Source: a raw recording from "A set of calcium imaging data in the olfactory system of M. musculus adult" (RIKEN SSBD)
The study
The authors use two-photon calcium imaging in living adult mice to compare activity in the olfactory system during nasal airflow and during odors at several dilutions, in sensory neurons, their axon terminals in glomeruli, and mitral/tufted cells.

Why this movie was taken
It is one trial of a concentration series that includes a blank and two odors ('Hex' and butyric acid), each at 1:100 and 1:8100. Here the odor is 'Hex' (hexanoic acid or hexanal) at 1:8100, read from the file label. The mouse is tracheotomized, with artificial sniffing at one cycle per 0.6 s (inferred). GCaMP3 is in mitral/tufted cells, probably their dendrites in glomeruli (inferred). Both panels show the same 509 x 24 µm strip. Top: fluorescence in gray. Bottom: dF/F against the mean of 48-53 s, with a 4 µm blur: black no change, red +30%, yellow +80%, white +150% or more, blue -25%, cyan -50%. Frames are 0.106 s apart, each the mean of 3 scans, covering 48.0-69.8 s of a 73 s recording. Odor onset was not recorded; about 55 s is inferred from sampled trials of the series. No motion or bleaching correction.

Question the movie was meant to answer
Does mitral/tufted cell calcium change around the time of a dilute odor, and if so where, when and in which direction?

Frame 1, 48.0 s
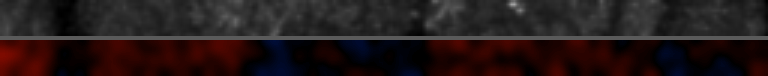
Mitral and tufted cells are the output neurons of the olfactory bulb. Each typically sends one apical dendrite into a single glomerulus, where its tuft receives glutamate from the axons of sensory neurons sharing one odorant receptor. Periglomerular and granule cells inhibit them, so an odor can raise activity in some glomeruli and lower it in others. GCaMP3 reports their calcium, which follows spikes and dendritic depolarization with a lag of tenths of a second. In other work, nasal airflow alone can drive these cells, partly because sensory neurons respond to mechanical stimulation. The experiment asks whether dilute 'Hex' adds a response beyond that airflow-driven activity.

The strip probably crosses several glomeruli: textured, moderately fluorescent neuropil is broken by dark gaps that could be glomerular borders or blood vessels. The few brightest spots may be dendrites or cell bodies with more indicator.

The cells are now at their pre-odor baseline, about 7 s before the inferred onset. Calcium sits modestly above its 48-53 s mean in the tissue at one end and in two broad neighboring stretches, and slightly below it in small patches between. This could be ongoing or sniff-locked activity, but one frame cannot separate that from noise or slight motion.

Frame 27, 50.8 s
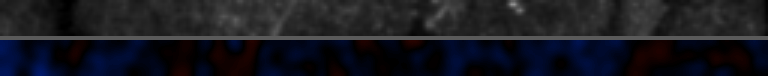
The mitral and tufted cells are at baseline, but they are not idle: their calcium already rises and falls about every 0.6 s, as expected if each artificial sniff drives them without odor. The tissue at the end that started high peaks again near 48.7, 49.2, 49.8 and 50.3 s and falls below its mean in between, so its raised calcium at 48.0 s was one phase of this cycle. Most regions swing by only 5-8% around the mean. In other work, sensory neurons and mitral/tufted cells lock to sniffing without odor, partly through mechanosensation [PMC7378796].

One sniff brings more. At 49.2 s a narrow band of textured neuropil reaches about 17% and the broad stretch with the brightest processes about 10%, both with fairly sharp borders, while the neuropil between them stays near its mean. The end tissue also peaks about 0.05 s after the broad stretch in most cycles. Regional borders and lags suggest local input more than brain movement. Sideways movement is below about 0.3 µm; focus shifts cannot be excluded. Any odor response must outlast or exceed these cycles.

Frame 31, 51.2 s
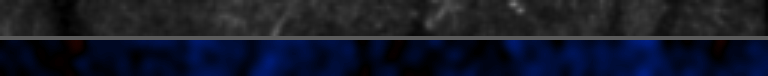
The mitral and tufted cells remain at baseline, completing one more sniff-sized cycle with no lasting change. Calcium rises by about 5-6% in the narrow textured band at 50.9 s, in the broad stretch with the brightest processes at 51.0 s, and in the far-end tissue at 51.0-51.1 s. The central stretch between them mostly stays at or below its mean. By 51.2 s nearly the whole strip is slightly low.

The previous low came at 50.7 s and this one follows at 51.2-51.3 s, so the spacing fits the 0.6 s artificial sniff. The staggered peaks could reflect glomeruli receiving airflow-driven input at slightly different phases of each sniff. The dip across the strip is probably the trough between two sniffs and needs no synchronized inhibition, though a small focus shift with each cycle cannot be excluded.

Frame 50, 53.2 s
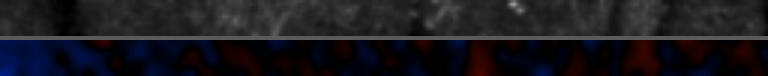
The mitral and tufted cells are still at baseline about 2 s before the inferred odor onset, cycling with the artificial sniff and showing no rise or fall that lasts. The broad stretch with the brightest processes peaks near 51.5, 52.1 and 52.8 s and is low near 51.8, 52.4 and 53.1 s, a spacing of about 0.6 s. Airflow is probably driving the sensory axons and, through them, the dendrites. The blank trial shows the same small cycle, so odor is not needed for it.

Regions do not peak together. At 51.5 s the broad stretch leads at about 10%, and the far-end tissue reaches 11% one frame later. That lag, about 0.05 s on average over baseline, suggests glomeruli receive airflow-driven input at different phases. The narrow textured band barely rises in these cycles, unlike at 49.2 s, so its drive varies from sniff to sniff.

By 53.2 s that far end is low again and the rest is patchy, so no glomerulus yet shows sustained excitation or inhibition.

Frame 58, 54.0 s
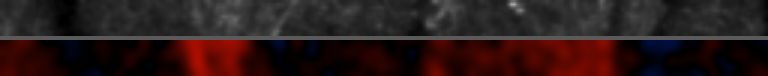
Two groups of mitral and tufted cell dendrites are probably excited together again by a sniff, as at 49.2 s. Calcium is slightly low along nearly the whole strip at 53.6-53.7 s. By 53.9 s it has risen to about 17% above the mean in the narrow band of textured neuropil and about 12% in the broad stretch containing the brightest processes, and it is still up at 54.0 s. The tissue between them and that beyond the dark gap stay near their means, while the far end rises slightly. Focus shift alone would be unlikely to spare the neighbors so cleanly.

Sharp borders are expected if each glomerulus pools axons of one receptor type. A weaker, more widespread rise at 53.3 s faded within a frame or two; the 0.6 s spacing suggests the next sniff brought stronger drive. Because the same pair rose by the same amount at 49.2 s, and the blank trial also has isolated rises of about 15% in this band, airflow or spontaneous variation explains this better than early odor.

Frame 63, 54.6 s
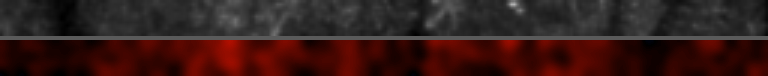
The two dendrite groups that rose at 54.0 s have been excited again about 0.6 s later, which fits input arriving once per artificial sniff. Both fall by 54.2 s, then rise together at 54.5 s, to about 12-15% in the narrow band and 9% in the broad stretch. This repetition supports separate glomeruli driven by their own sensory axons, but not yet a sustained response.

The two groups differ in the trough: the band stays near 3% above its mean, while the broad stretch drops just below it, along with most of the strip. The band's calcium may not clear fully between sniffs. The broad stretch loses its signal within about 0.3 s. Since the reference level is itself an average over airflow-driven cycles, a dip below it can be normal decay between sniffs; a small focus shift could add to it.

By 54.6 s a weak rise of 6-9% also covers the neighboring neuropil. This could be broader recruitment or movement. Airflow alone can explain the repeated drive.

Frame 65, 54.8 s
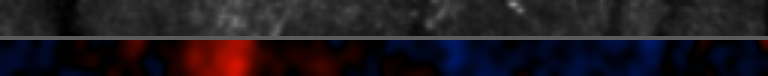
One group of mitral and tufted cell dendrites now separates from the rest. The narrow band of textured neuropil climbs to nearly 20% above its mean by 54.8 s, while the broad stretch with the brightest processes falls slightly below its own, as it does in the trough of every sniff cycle. The band is about 45 µm wide with an abrupt edge on one side, as expected if the strip cuts through a single glomerulus whose sensory axons share one receptor; mouse glomeruli have a median effective diameter near 78 µm [PMC12686850], so this could be an off-center cut.

The band had dipped to about 9% at 54.7 s and rebounded one frame later. The time since its last peak is only about 0.2 s, too soon for another 0.6 s airflow cycle, and at this moment the other regions are falling. New input that arrives earlier in the sniff than the airflow-driven input would look like this. One frame cannot show it: whether the band is responding to odor depends on its staying raised.

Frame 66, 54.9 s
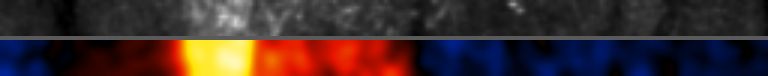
A strong burst of excitation has reached the mitral and tufted cell dendrites of the narrow band. Within about 0.1 s their calcium climbs from about 20% to roughly 105% above the mean, far beyond any baseline swing. The neuropil beside it, about 100 µm wide, goes from near baseline to about 30% and stops sharply at a dark gap. That step suggests a second glomerulus with weaker or later drive, because scattered light from the band should fade gradually. Fine processes brighten in both regions.

The timing fits the inferred onset near 55 s, and neither region rises in the blank trial, so odor-driven glutamate release from sensory axons is the likeliest cause. The band's receptor may be the more sensitive to 'Hex'. The band's rebound at 54.8 s now looks like the start of this response.

The broad stretch with the brightest processes is about 6% low, at the trough of its sniff cycle. Odor input to the band is therefore arriving at a phase when airflow-driven calcium elsewhere is lowest. The low is within baseline range and does not show inhibition.

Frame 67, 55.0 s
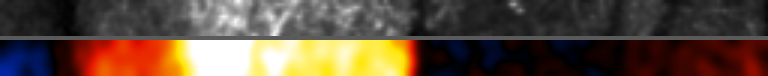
The mitral and tufted dendrites are still being excited, and the response is growing and spreading to a third region. In about 0.1 s, calcium in the narrow band reaches at least 150% above its mean, where the display saturates. The neuropil beside it climbs from 30-40% to roughly 80-120%. On the band's other side, about 60 µm of tissue goes from near baseline to 30-40%, up to another dark gap.

This order could mean the band's sensory axons fire first, or that weaker inputs starting together take longer to stand out. GCaMP3's lag cannot separate these. Some of the third region's rise may be light from the band, but its patchiness suggests local dendrites respond too.

The band and its stronger neighbor now nearly merge, so my two-glomerulus reading is less secure; one unevenly driven glomerulus is possible.

Beyond the sharp border, the broad stretch with the brightest processes stays near baseline, so the drive remains selective. The low tissue past the opposite gap is not yet clear inhibition.

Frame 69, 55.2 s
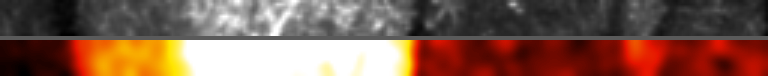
The mitral and tufted dendrites in the responding region are still strongly excited, but their steep rise is now slowing. By 55.1 s the stronger neighbor has joined the narrow band at or above 150%, where the dF/F display saturates. The fluorescence panel is barely saturated: there the band gains little between 55.1 and 55.2 s, so its fastest calcium entry has passed. About 150 µm would be wide for one mouse glomerulus, whose median effective diameter is near 78 µm [PMC12686850], which favors two. The third region reaches about 70% and slips slightly by 55.2 s.

The rest of the strip also brightens at 55.1-55.2 s. The broad stretch with the brightest processes reaches about 15%, a narrow patch between two dark gaps about 30%, and the far tissue beyond it nearly 20%. The patch may be another weakly driven glomerulus. The wider rise follows those at 53.3, 53.9 and 54.5 s by about 0.6 s, so the next sniff carries it. In the blank trial the patch and far tissue rise similarly at this time (about 16% and 20%), so they need not be responding to 'Hex'. The low beyond the opposite gap has disappeared; it was a cycle trough, not sustained inhibition.

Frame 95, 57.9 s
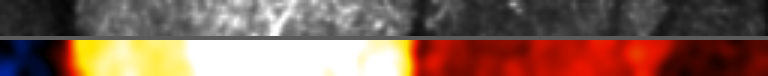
The mitral and tufted dendrites have moved from a rapid rise to sustained excitation on which every sniff is visible, probably because each airflow cycle brings fresh 'Hex' to the sensory axons. The third region peaks at about 105-125% near 55.7, 56.3, 56.9 and 57.4 s and drops to 65-80% between. The core, about 150 µm wide, mostly saturates the dF/F display, but its fluorescence cycles too, and the band's troughs fall to about 120% by 57.7 s. Low calcium at 56.6 and 57.8 s is therefore a trough between sniffs.

The regions keep different times within each sniff. The narrow band peaks first, the third region about 0.05 s later, the stronger neighbor about 0.1 s after the band, and the broad stretch about 0.15 s after it. Before odor the band and broad stretch peaked almost together, so odor has advanced the band's phase. A step in phase at the band's edge supports separate glomeruli and cannot come from one shared movement.

Beyond the sharp border, the broad stretch builds over three sniffs to peaks of 15, 29 and 40%, then holds 40%. It peaks near 7-16% in the blank, so some of this is probably odor-driven. Slower input or lateral excitation is possible. The narrow patch peaks near 50%.

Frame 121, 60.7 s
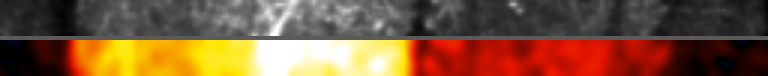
The mitral and tufted dendrites remain excited, cycling with every sniff, while the response slowly weakens in some regions more than others. The band loses most: its fluorescence peaks fall gradually with each sniff and its troughs drop from about 113% above the mean at 58.4 s to 90% at 60.2 s. The third region's peaks fall only from about 127% to 108%, and the stronger neighbor still saturates the display at most peaks. Sensory adaptation, local inhibition or falling odor could cause the decline; bleaching alone would not differ so much between neighbors.

At 60.7 s the band is near 86% and the third region near 69%, while the tissue around a thick dendrite-like process stays at 150% or more. Much of this contrast is timing: the band and third region are near their sniff trough, and the neighbor, whose cycle runs about 0.1 s later, has further to fall. Such different timing across one border makes the band and neighbor likely separate glomeruli.

The broad stretch keeps swinging between about 12-18% and 33-41%, with only slightly lower peaks. The far tissue's peaks fade from about 20% to 11%.

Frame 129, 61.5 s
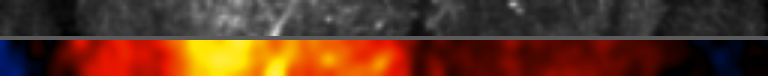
The mitral and tufted dendrites are losing much of their excitation, and the core's two parts do so at different times. Between 60.7 and 61.0 s calcium in the narrow band climbs from about 85% to nearly 145%, a full sniff-driven burst, while its neighbor falls from about 136% to 100% and then regains only about 110%. Movement in opposite directions cannot be a uniform brightness change and strengthens the case for two glomeruli. By 61.5 s the band holds near 80%, whereas most of the neighbor is at about 50% and the third region at 30%.

The neighbor and third region abruptly miss most of a sniff-sized peak here after a slow decline, so odor delivery probably ended near 61 s. The weak rise in the blank trial also ends at about this time, as expected if both follow the same valve. The band that responded first now outlasts the rest, as expected if its receptor is the more sensitive to remaining 'Hex'; local inhibition or slower unbinding could also contribute.

The broad stretch and the narrow patch between gaps peak at 30-33% around 61.1 s, then drop to about 10%. Lows at 60.8-60.9 and 61.4-61.5 s fit the sniff cycle.

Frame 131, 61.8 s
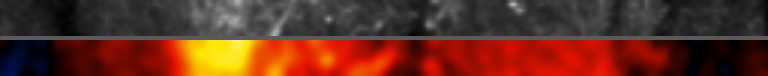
The mitral and tufted dendrites of the narrow band stay strongly excited while both of its flanks keep losing calcium, so the response is shrinking back toward the group that rose first. The band rises from about 70% at 61.4 s to a small peak near 93% at 61.7 s and is at 80% by 61.8 s, a weaker burst than the previous sniff's. Meanwhile the third region falls from about 30% to 15-18% and the neighbor from about 50% to 35%, with a few fine processes and spots still higher. The band is again about 45 µm wide with steep edges on both sides, which supports a single glomerulus whose sensory axons are still being driven. Because the third region is now so low beside a bright band, scattered light can explain little of its earlier peaks above 120%; its own dendrites probably responded.

The broad stretch rises from about 12% to 20-25%, and the narrow patch between gaps also recovers. This comes about 0.6 s after their 61.1 s peak, as expected if a sniff renews weak input, though airflow alone might suffice. A uniform brightness change cannot produce opposite movements in the broad stretch and the third region.

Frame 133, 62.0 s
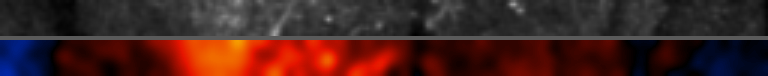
The mitral and tufted dendrites of the narrow band are now losing calcium too, from roughly 80% above the mean to about 47% within 0.2 s. That pace is plausible for GCaMP3 if sensory input has paused between sniffs. The stronger neighbor also loses calcium, from about 36% to 26%, a smaller share, with its fine processes standing out, so the lead of the band over its neighbor shrinks for the moment.

The broad stretch with the brightest processes drops from about 24% to 8%, and both ends of the strip dip below their means. These lows come about 0.6 s after those at 61.4 s, as expected for a trough between sniffs, so the next sniff may partly restore the signal. The broad stretch's fall is part of a cycle it has shown since baseline, when it already swung by 10% or more within 0.3 s, so movement is not needed to explain it, though a focus shift cannot be ruled out. The ends' lows are close to baseline swings and too brief to show inhibition.

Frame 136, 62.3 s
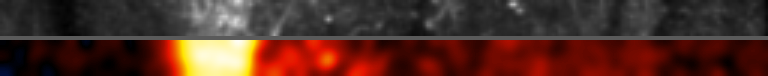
The mitral and tufted dendrites of the narrow band are strongly excited again, while the rest of the former core is not. Their calcium climbs from roughly 47% to 78% at 62.1 s, 119% at 62.2 s and about 130% by 62.3 s, slowing in the last step. The drop at 62.0 s was therefore a trough between sniffs.

The neighbor holds near 23% and the third region near 10%, both right beside the steep rise. This separation makes a single unevenly driven glomerulus unlikely and rules out movement affecting the whole strip as the main cause. Renewed sensory input to one glomerulus fits best. The burst exceeds the 93% of the previous cycle, so steadily fading 'Hex' cannot alone explain it; varying odor delivery, a brief change as delivery ends, or relief from local inhibition could.

The broad stretch falls to near 4% at 62.1 s and recovers to only 13% by 62.3 s, as both ends lose their lows. That weak rise resembles its sniff-locked baseline swings.

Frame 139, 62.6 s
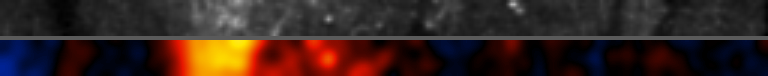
The mitral and tufted dendrites of the narrow band have finished their latest burst and are losing calcium. The signal falls steadily from about 130% above the mean at 62.3 s to roughly 107%, 87% and then 70% by 62.6 s. Nearly halving in about 0.3 s is plausible for GCaMP3 once calcium entry drops, so sensory input has probably paused or weakened. The fall comes about 0.6 s after the band's trough at 62.0 s, which continues the cycle it has followed through the whole response and supports drive renewed by each artificial sniff.

The stronger neighbor slips only slightly, from about 24% to 18%, with one small bright spot standing higher. It barely follows the band's burst or fall, so its remaining calcium is probably slow decay or weak steady drive.

The broad stretch loses its 13% by 62.6 s, and the end nearer the band dips to about -7%. These lows match the troughs at 61.4 and 62.0 s and are no deeper than baseline troughs, so sniff timing explains them better than lasting inhibition.

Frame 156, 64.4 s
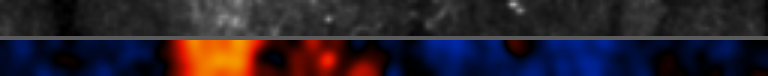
The mitral and tufted dendrites of the narrow band continue their sniff cycle, three bursts in 1.8 s, while the rest of the former core stays out of it. Their calcium rises from about 70% above the mean to roughly 130% at 62.9 s, 123% at 63.5 s and 111% at 64.1 s, falling back to about 73%, 63% and 55% between. The 0.6 s spacing fits the artificial sniff, strengthening the case that each airflow cycle renews sensory input to this glomerulus. Incomplete clearing between bursts leaves its calcium raised, but the lower peaks and troughs suggest the drive is starting to weaken.

The neighbor barely cycles and slips smoothly from about 18% to 8%, with a few spots higher. The third region is back near baseline.

The broad stretch swings in step with the band but weakly, from about +11% to −5% at first and from near +4% to −8% by 64.4 s. The size of these swings matches its baseline cycle; the whole cycle has slid down a few percent. The blank trial drifts to similar or deeper lows late in its recording, so odor-driven inhibition is not needed to explain them.

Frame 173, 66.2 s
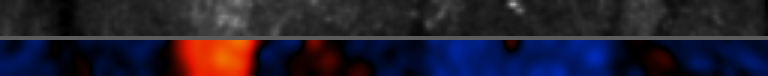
The mitral and tufted dendrites of the narrow band are still being excited once per sniff, but each burst now leaves less calcium behind. Their signal peaks at about 104% above the mean at 64.6 and 65.2 s and 93% at 65.9 s, below the 110-130% of earlier cycles, and the troughs fall from about 55% to 42% by 66.2 s. Weakening sensory drive fits this best, from fading 'Hex', receptor adaptation or presynaptic inhibition of the sensory axons; these frames cannot separate them. Airflow alone drove nothing this strong before 54.9 s or at any time in the blank trial, so some odor probably remains.

The neighbor fades from about 8% to baseline without clear cycling, as expected of slow calcium clearance; only small spots stay higher.

The broad stretch drops to about −9% in each trough and returns to near its mean at most peaks. The blank trial's late lows reach −10 to −12% in the same tissue, so these lows are not evidence of odor-driven inhibition; slow drift or bleaching under the sniff cycle fits better. The neighbor's steadiness argues against shared movement as the main cause of the band's swings.

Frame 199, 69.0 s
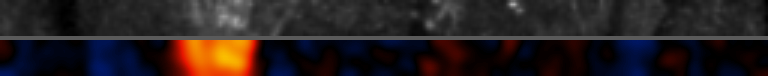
The mitral and tufted dendrites of the narrow band are still being excited about 14 s after the inferred onset, but more weakly with nearly every sniff. Their calcium peaks at about 81% above the mean at 66.4 s, 84% at 67.0 s, 74% at 67.7 s, 68% at 68.2 s and 66% at 68.8 s, and the troughs slide from about 42% to 32%. The 0.6 s spacing is unbroken. Peaks and troughs fall together, so the drive per sniff has probably shrunk, leaving calcium that is either incompletely cleared or sustained by residual 'Hex'.

The stronger neighbor is within baseline flicker and its last raised spots fade, so only one glomerulus, the first to respond, clearly remains active.

The broad stretch falls to about −9 or −10% in its troughs but is slightly above its mean at 68.2 and 69.0 s, which argues against lasting inhibition. At 67.6 s it is still about 7% low while the band is already near its peak, so the band keeps a small lead in the sniff and shared movement cannot be its main driver.

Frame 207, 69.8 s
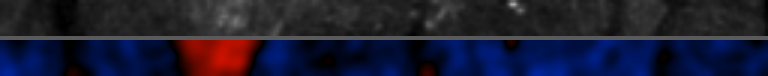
The mitral and tufted dendrites of the narrow band go through one more sniff-sized cycle and then drop to their lowest calcium since the response began. The signal falls from about 56% above the mean to 29% by 69.2 s, climbs back to 60% at 69.4-69.5 s, then sinks to about 20% by 69.8 s. Each trough since 67.4 s has been a little lower than the one before (about 39, 35, 32 and 29%), so this low continues a steady decline. Weakening 'Hex' input is the likeliest cause, although a mild strip-wide dip adds to the last low.

The band rebounds at 69.4 s while most other tissue is still slightly low and catches up only patchily a frame later, so local input drives it more than shared movement.

Across the trial, calcium mainly rises: several regions are excited from about 54.9 s, one glomerulus stays active, and no region shows convincing inhibition. The blank trial has no such rise in the band or the tissue on either side, which supports attributing it to 'Hex'.

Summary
Mitral and tufted cell dendrites receive glutamate in glomeruli from sensory axons sharing one receptor, and GCaMP3 reports the resulting calcium. From 48.0 s their signal already cycled weakly every 0.6 s, as expected of airflow-driven input from the artificial sniff; the blank trial does the same. A narrow band and the broad stretch rose together more strongly (10-17%) at 49.2 and 53.9 s, without odor being needed. At 54.9 s calcium rose abruptly in the band, about 45 µm wide and probably one glomerulus. By 55.1 s the neighbor on one side was also near or above 150%, and the flank on the other side went on to peaks of 105-127%. All these regions cycled with every sniff throughout, and the response declined slowly until about 61 s. Both flanks then collapsed by 61.5-61.8 s, probably because odor delivery ended. The band alone kept bursting about every 0.6 s, from about 130% at 62.3 s to 60% at 69.4 s, and was still about 20% above its mean at 69.8 s. Lingering odor, adaptation or inhibition could shape this slow decline.

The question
Largely answered. Calcium clearly changes, upward, from 54.8-54.9 s, close to the inferred onset. Between about 55 and 61 s strong excitation fills about 220 µm between two dark gaps; after 62 s it is confined to the band. In the blank trial the same tissue stays within about 20% of its mean, and the 1:100 'Hex' trial gives nearly the same regions, sizes and order, whereas butyric acid gives a different map. The rise is therefore very probably a response to 'Hex'. The broad stretch also rises more than in the blank (peaks near 40% against 16%). The far tissue rises about 20% or more in both, so that part need not be odor. No region shows convincing inhibition: late lows near −10% are as deep in the blank. Odor onset was not recorded and each condition is one trial. The similar response at 1:100 means this movie cannot show that the response is small because the odor is dilute; it may be near its maximum at both.

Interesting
1. The band responds first and outlasts its neighbors, in this trial and at 1:100. Its receptor may be more sensitive to 'Hex', or its neighbors may be more strongly inhibited. I am confident of the order and, because timing steps sharply at the band's edge, fairly confident that these are separate glomeruli. Mapping sensory axons and testing much weaker dilutions would decide.

2. Odor changes when in the sniff the band is active. Before odor the band and broad stretch peak almost together; during odor the band peaks about 0.15 s earlier, and afterward the lead shrinks to about 0.03 s. The shift repeats at 1:100 and is absent in the blank. Glomeruli may signal odor by phase as well as by amount, though GCaMP3 rise times could contribute. Comparing with recorded airflow and a faster indicator would test it.

3. The broad stretch beyond the sharp border builds over the first three sniffs, to 15, 29 and 40%. This could be slow sensory input or lateral excitation, and I have moderate confidence that it is partly odor-driven because it exceeds the blank. Repeats with motion correction, plus simultaneous axon imaging, could separate these.

